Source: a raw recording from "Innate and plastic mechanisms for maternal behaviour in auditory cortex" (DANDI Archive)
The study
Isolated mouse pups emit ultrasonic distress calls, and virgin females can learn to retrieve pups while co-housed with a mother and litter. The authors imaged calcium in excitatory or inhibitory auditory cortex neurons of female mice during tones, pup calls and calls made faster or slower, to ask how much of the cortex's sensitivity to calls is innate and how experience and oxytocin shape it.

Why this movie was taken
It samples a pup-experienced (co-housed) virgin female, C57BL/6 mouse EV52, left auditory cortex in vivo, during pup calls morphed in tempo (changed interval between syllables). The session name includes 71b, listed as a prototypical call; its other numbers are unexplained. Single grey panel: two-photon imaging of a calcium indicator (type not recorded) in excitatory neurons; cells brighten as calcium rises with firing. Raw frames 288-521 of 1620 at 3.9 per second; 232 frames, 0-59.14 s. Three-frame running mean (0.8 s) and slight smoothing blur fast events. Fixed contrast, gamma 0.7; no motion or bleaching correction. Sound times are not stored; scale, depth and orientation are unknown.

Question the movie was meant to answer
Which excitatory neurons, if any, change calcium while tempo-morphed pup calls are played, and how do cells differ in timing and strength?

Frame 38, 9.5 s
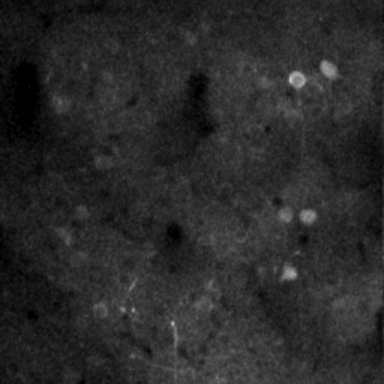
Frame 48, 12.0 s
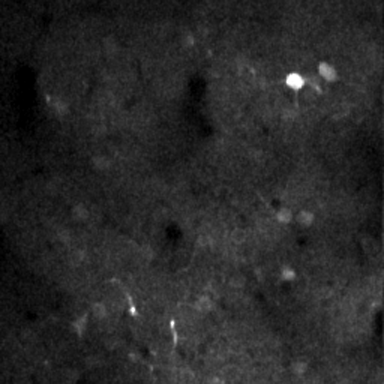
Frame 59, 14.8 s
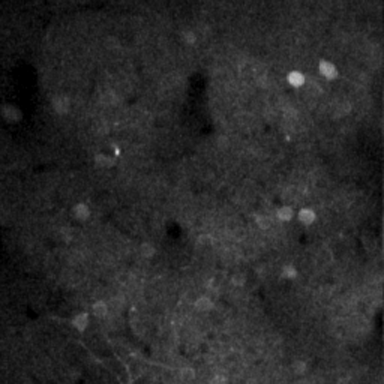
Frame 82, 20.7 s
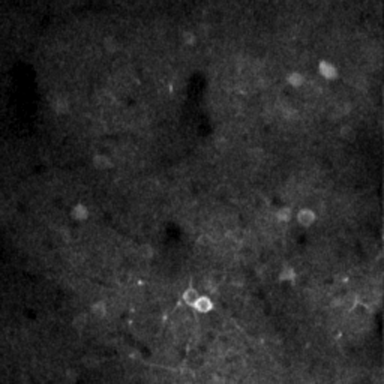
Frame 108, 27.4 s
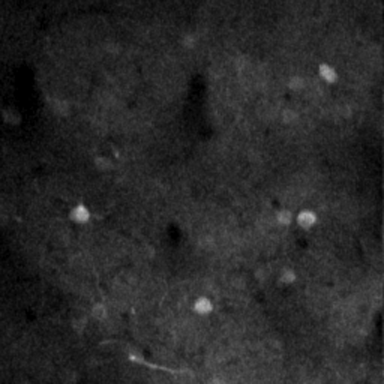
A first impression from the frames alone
Two distant neurons fire together in all three strong bursts of the burster. In the frames the burster is strongly active at about 10-12, 42-43 and 48 s. The lower-edge neuron's three clear responses fall at about 11, 42-43 and 47-48 s, each within roughly a second of the burster. Most neurons between them stay quiet. The lower-edge neuron follows twice and leads slightly once, which argues against a simple one-way drive. Cortical cells can share selective input without being neighbours, so this may be a small co-tuned assembly or two cells answering the same morph (inference). It is the most repeatable distant pairing in the movie. It was picked after the fact, and two of the three events lie in the busiest period.

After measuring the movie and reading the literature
Two far-apart neurons coincide in one clip only
In one minute of imaging, two widely separated hearing-cortex neurons brightened within about a second of each other three times, but in two other minutes from the same patch of brain the first fired four times while the second stayed silent, so firing by the first does not always bring the second with it, and why they coincided is untested.

Two tests that this claim needs could not be run: no sound times exist, and the rest of the session was not available. A third, repetition in other recordings of the same field, went against a fixed pairing.

What is seen. A round neuron near the upper right, B, and a multipolar neuron at the lower edge, E, brighten together at about 10, 42 and 47 s: 3 of 3 strong B bursts, 3 of 4 counting a small B onset at 15.4 s. Half-rise times differ by 0.84, 0.31 and 0.76 s, with B first twice and E once. E shows a soma and dendrites and lies 286 px away, so drift, bleed-through or the 0.8 s averaging cannot produce the coincidence. The averaging does make the order within an event meaningless, and choosing this minute and this pair could have selected it.

Two other clips show the same field, with E's dim resting soma still in plane. There B has four onsets, two of them strong, and E joins none (0 of 4). Over three minutes, 3 of 8 B onsets have E. This rules out that B always brings E along. It says nothing on whether E fires without B, because E had no clear onset there. The contrast between clips is also statistically weak (Fisher p=0.14), and the sounds may differ between sessions.

Chance within the clip gives mixed evidence. For this pair alone the coincidence is tight: 4 of 232 shifts keep all three matches, and jittering E by up to 10 s does so in 1.7%, though by up to 3 s in 7.9%. But the pair was chosen by eye. Among ten cells with three or more onsets, two other pairs match as fully, and shuffles give at least one full match 62% of the time, or 11% by a stricter count; three or more full matches have P=0.06. Two events fall in the busiest stretch, and B is not E's best correlate (0.54, against 0.86 for a cell with one onset).

My reading, which is inference: a selected coincidence helped by busy periods is likeliest (about 50%). Shared response to a sound (25%) or shared state (22%) remains open, and fixed coupling is unlikely. The claim extends to one pair of cells in one mouse.

Even if real, it would be ordinary. In mouse auditory cortex, sparse ensembles differ between repeats of a sound and co-tuned cells are spread across the field (PMC12685297); correlations depend only weakly on distance (PMC8354639). Nothing new is established. The source paper could not be opened; its record does not mention pairs.

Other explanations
1. Both cells answer the same sound, or morph, in this recording (about 25%). For: session stimuli may differ; all of E's onsets fall in this one recording (P=0.037 if its rate were equal over the three clips); no consistent leader. Against: B fires without E in 4 of 4 onsets elsewhere, including one in another tempo-morph session; no sound times. 2. Shared arousal or movement state (about 22%). For: many cells are active at 41-50 s; brain displacement accompanies event 1 (under 1 px) and follows event 3 (4-5 px). Against: E stays low during most of the large displacement at 50-56 s; no marked displacement at event 2; no behaviour record. 3. Fixed drive of E by B, or an assembly in which B always recruits E (about 2%). Against: 5 of 8 B onsets lack E, and the lag changes sign. 4. Drift, bleed-through or filtering (under 1%). Against: 286 px apart, separate dendrites, different decay.

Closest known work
Nearest, PMC12685297 (passages opened): mouse auditory cortex; repeats of one sound recruit differing sparse ensembles, co-tuned cells spread across the field. Same: scattered cells co-active on some occasions and not others. Differs: tones, known times, many trials. PMC8354639 (passages opened): signal and noise correlations in mouse auditory cortex depend only weakly on distance (R2 about 0.01-0.02 in the values read), and blurred fluorescence biases correlation estimates. PMC8376248 (passages opened): visual cortex ensembles, some present in one session only, tested against shuffles. PMC2214813 (abstract only): sparse sound responses in unanesthetized auditory cortex. What is left as new: nothing established; only this particular pair during tempo-morphed pup calls.

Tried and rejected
Automatic search for matched distant pairs in all six movies found none but also missed B-E (failed control), so it counts for nothing. Neuropil autocorrelation for a sound rhythm: weak peaks (0.13-0.25) at inconsistent lags. The first onset count crashed and was redone. At the lowest threshold (0.2) E has one onset in 15980609, at 11.5 s, without B; it is near noise. E's silence does not come from neuropil subtraction: raw peaks there are 0.19-0.27 against 4.7-5.0 in the main clip. A third cell, c44, also matches B in the main clip (3 of 3 c44 onsets) and in 2 of 4 onsets in 15980606; post hoc, not claimed.

